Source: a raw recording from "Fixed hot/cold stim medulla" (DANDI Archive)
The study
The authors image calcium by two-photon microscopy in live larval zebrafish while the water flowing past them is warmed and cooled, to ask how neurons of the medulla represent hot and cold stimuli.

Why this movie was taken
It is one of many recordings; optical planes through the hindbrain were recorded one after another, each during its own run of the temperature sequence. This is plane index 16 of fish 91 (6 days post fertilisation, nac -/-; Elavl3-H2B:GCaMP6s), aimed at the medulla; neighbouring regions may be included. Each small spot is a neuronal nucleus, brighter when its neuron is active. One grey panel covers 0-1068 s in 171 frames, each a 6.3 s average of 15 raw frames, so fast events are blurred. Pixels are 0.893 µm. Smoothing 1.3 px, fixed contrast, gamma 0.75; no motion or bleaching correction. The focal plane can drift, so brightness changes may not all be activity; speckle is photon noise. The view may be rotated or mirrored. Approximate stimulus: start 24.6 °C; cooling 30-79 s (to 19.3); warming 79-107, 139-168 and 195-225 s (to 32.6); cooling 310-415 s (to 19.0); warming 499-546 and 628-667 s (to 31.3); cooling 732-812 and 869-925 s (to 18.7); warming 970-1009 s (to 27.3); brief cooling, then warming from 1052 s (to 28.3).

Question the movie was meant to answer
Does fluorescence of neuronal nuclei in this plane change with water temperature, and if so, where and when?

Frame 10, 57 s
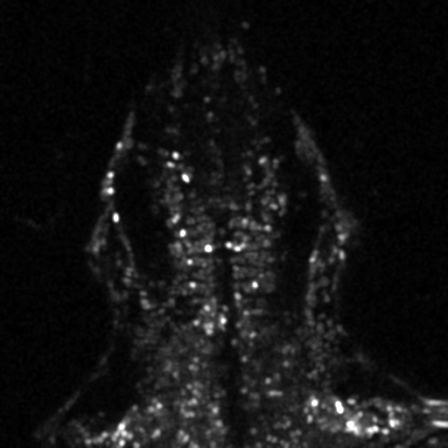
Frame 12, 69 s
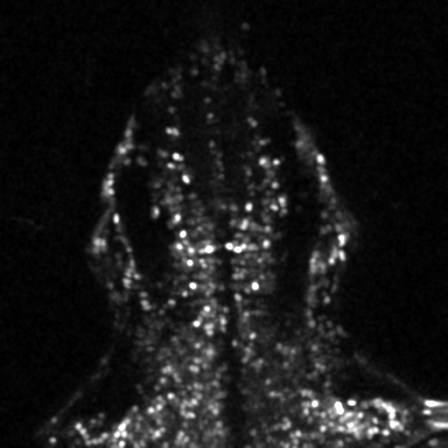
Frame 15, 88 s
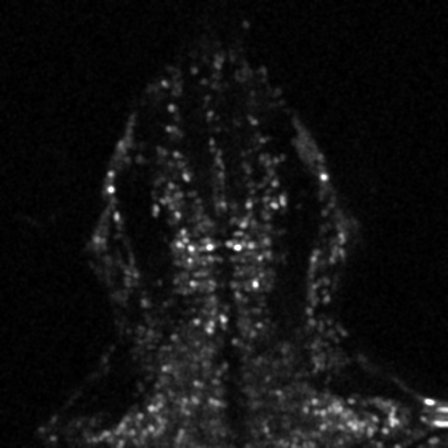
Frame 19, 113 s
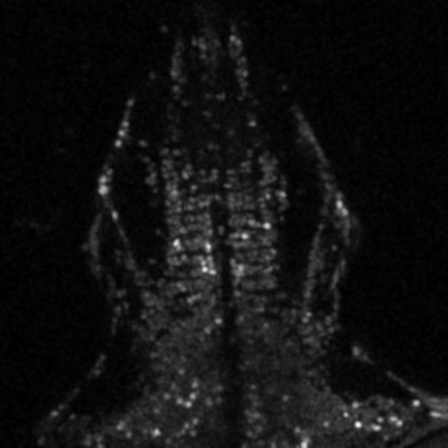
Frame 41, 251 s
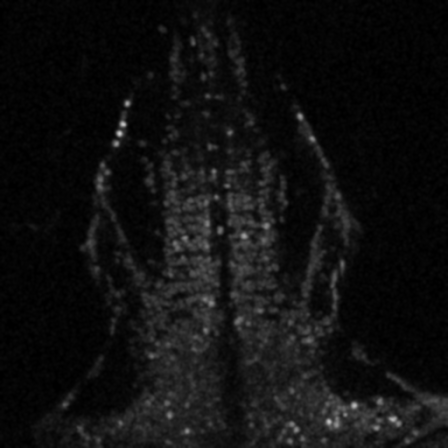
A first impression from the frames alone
Cold-driven population follows the fall in temperature and adapts while the water stays cold. Nuclei in the broad end brighten in all three strong coolings, to about 2.6 to 3 times the starting level. They peak before or near the end of each ramp (75, 408, 917 s) and then decline in constant cold, to near rest by 509 s at about 19 °C. A steady cold signal would stay up through the hold. The notes report the same rise and fall in other planes and fish, so focus is unlikely to be the main cause. Adaptation could lie in the afferents or in the hindbrain; waning arousal or a direct transient effect of cold on brain cells could look alike.

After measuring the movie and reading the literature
Fish hindbrain cold response fades in lasting cold
When the water cools below about 25 °C, many neurons in the hindbrain of a young zebrafish light up, and in most of them the signal drops by about half within a minute although the water stays cold.

What cannot be tested comes first. No movement was recorded, no hold was reached at different cooling speeds, and no afferents were imaged. So waning arousal, true rate dependence and the site of adaptation stay open.

What is seen is solid in planes 16, 14 and 12 of fish 91. The broad end of the tissue lights up in each strong cooling and fades while the water is still cold. In the main movie it peaks at 75, 408 and 911-917 s, and in the long hold it decays with a time constant near 50 s.

Focus was a larger worry than the first reader allowed: the optical plane moves with temperature and relaxes in holds, imitating adaptation. In the short third hold, early, late and baseline frames share a depth, and the decline is still there. Of nuclei chosen only because they answered the first cooling, 121 of 147 are lower late than early in both holds, and 109 of 147 after subtracting local background. In the long hold early and late frames differ in depth, so there the case rests on a baseline matched frame by frame.

Other results narrow the claim. Dim tissue between the nuclei brightens and fades too, so part of the signal is scatter, neuropil or a general change. In the short hold the decline is weak in fish 89 (0.81) and plane 3 (0.90), and in plane 3 only 44 of 107 nuclei fade in both holds. Some cells do not fade: 15 of 109 in the main movie. One control, unresponsive nuclei, failed.

The cells do not simply follow falling temperature: cooling from 31.5 to 25.5 °C gives almost nothing in the main movie. An adapting cold-level signal predicts left-out coolings with R2 0.88, a rate signal allowed only in the cold 0.84, steady cold 0.46 and rate alone 0.19. The first two cannot be told apart. I first read the half-maximum as a fixed threshold near 21 °C; across six movies it ranges from 18.8 to 23.6 °C, so I withdraw that.

That most responsive nuclei fade is seen; that this is sensory adaptation is inferred. A direct effect of cold on the dye should last as long as the cold. The hypothermic calcium surge known at 11 °C stays up until rewarming. Averaging and smoothing could not make a decline over 40-80 s.

The record holds no result, and ten searches found no paper for it. The nearest result is in mouse lamina I neurons, which are activated below 22-27 °C and adapt in stable cold. New here are the animal, the region and the slow time scale: a new case of a known kind.

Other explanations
1. Focal shift (about 5% as main cause in planes 16, 14, 12; more open in others). For: depth tracks temperature and relaxes in holds; the long-hold comparison is not depth-matched early to late. Against: same-depth frames are dim at 24-26 °C, bright at the end of cooling, dimmer later; decline persists in the shared-depth short hold.

2. Direct cold effect on indicator or scattered light (about 7%). For: dim tissue between nuclei brightens and fades too; indicator kinetics in cold were not measured. Against: a direct effect should last at constant temperature; decline survives local background subtraction.

3. Hypothermic calcium surge (about 8%). For: cooling larvae to 11 °C raises hindbrain calcium (PMC8996001). Against: that rise stays until rewarming; this one occurs at about 19-25 °C and fades in the cold, three times.

4. Waning arousal or movement (about 25%). For: field-wide bursts occur (616 s; also fish 89 and 73); no tail recording. Against: the 616 s burst lasts only a few frames, whereas the cold response is graded and each nucleus's fading repeats.

5. Ungated cooling-rate coding. Poor fit: R2 0.08-0.25 in five movies, 0.61 in fish 73.

6. Cooling-rate signal gated by cold with slow decay: nearly as good as adaptation of a cold-level signal; not excluded.

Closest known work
Nearest: PMC8374708 (opened), mouse lamina I spinal projection neurons. Same: cold thresholds mostly 22-27 °C, activity follows the temperature reached whatever the start, declines in stable cold. Differs: mouse spinal cord, ramps of 0.2-2 °C/s, skin probe. What is left as new is the larval zebrafish medulla, slow whole-fish cooling, and a decline followed over 40-80 s.

PMC8996001 (opened): larval zebrafish hindbrain cooled to 11 °C. Same: calcium rises in cold. Differs: stays up until rewarming, read as a possibly harmful surge.

PMC10310322 (opened): whole-brain thermal encoding in larvae, H2B-GCaMP6s. Same: clusters responding to slow cooling. Differs: 22-30 °C random waves, no long cold hold; that cluster is in the forebrain.

PMC13171105 (opened): mouse cold-selective lamina I cells; says Trpm8 afferents are likely to adapt at 25 °C. No fish, no imaged hold.

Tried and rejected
- A check: depth window too tight, no early frames in the long hold; redone in checks.
- A check: choosing nuclei on the peak of the same hold favours decline; replaced by choosing on cooling 1.
- Choosing only on late activity in hold 2 and testing in hold 3 gave declines in 79%, 70% and 53% of nuclei; in the other direction, late/early 0.55-0.66.
- Unresponsive nuclei as a focus control: 11-14 nuclei, inconsistent; not usable.
- The claim of a start-independent half-maximum was narrowed after a check.
- The first cooling cannot test adaptation, because the water rewarms at once.
- Adapted-difference models failed cross-validation in planes 14 and 12 (R2 below -7), but not in plane 3.
- In fish 73 the mild-cooling value of 1.79 overlaps a burst near 790 s, so it cannot test gating.

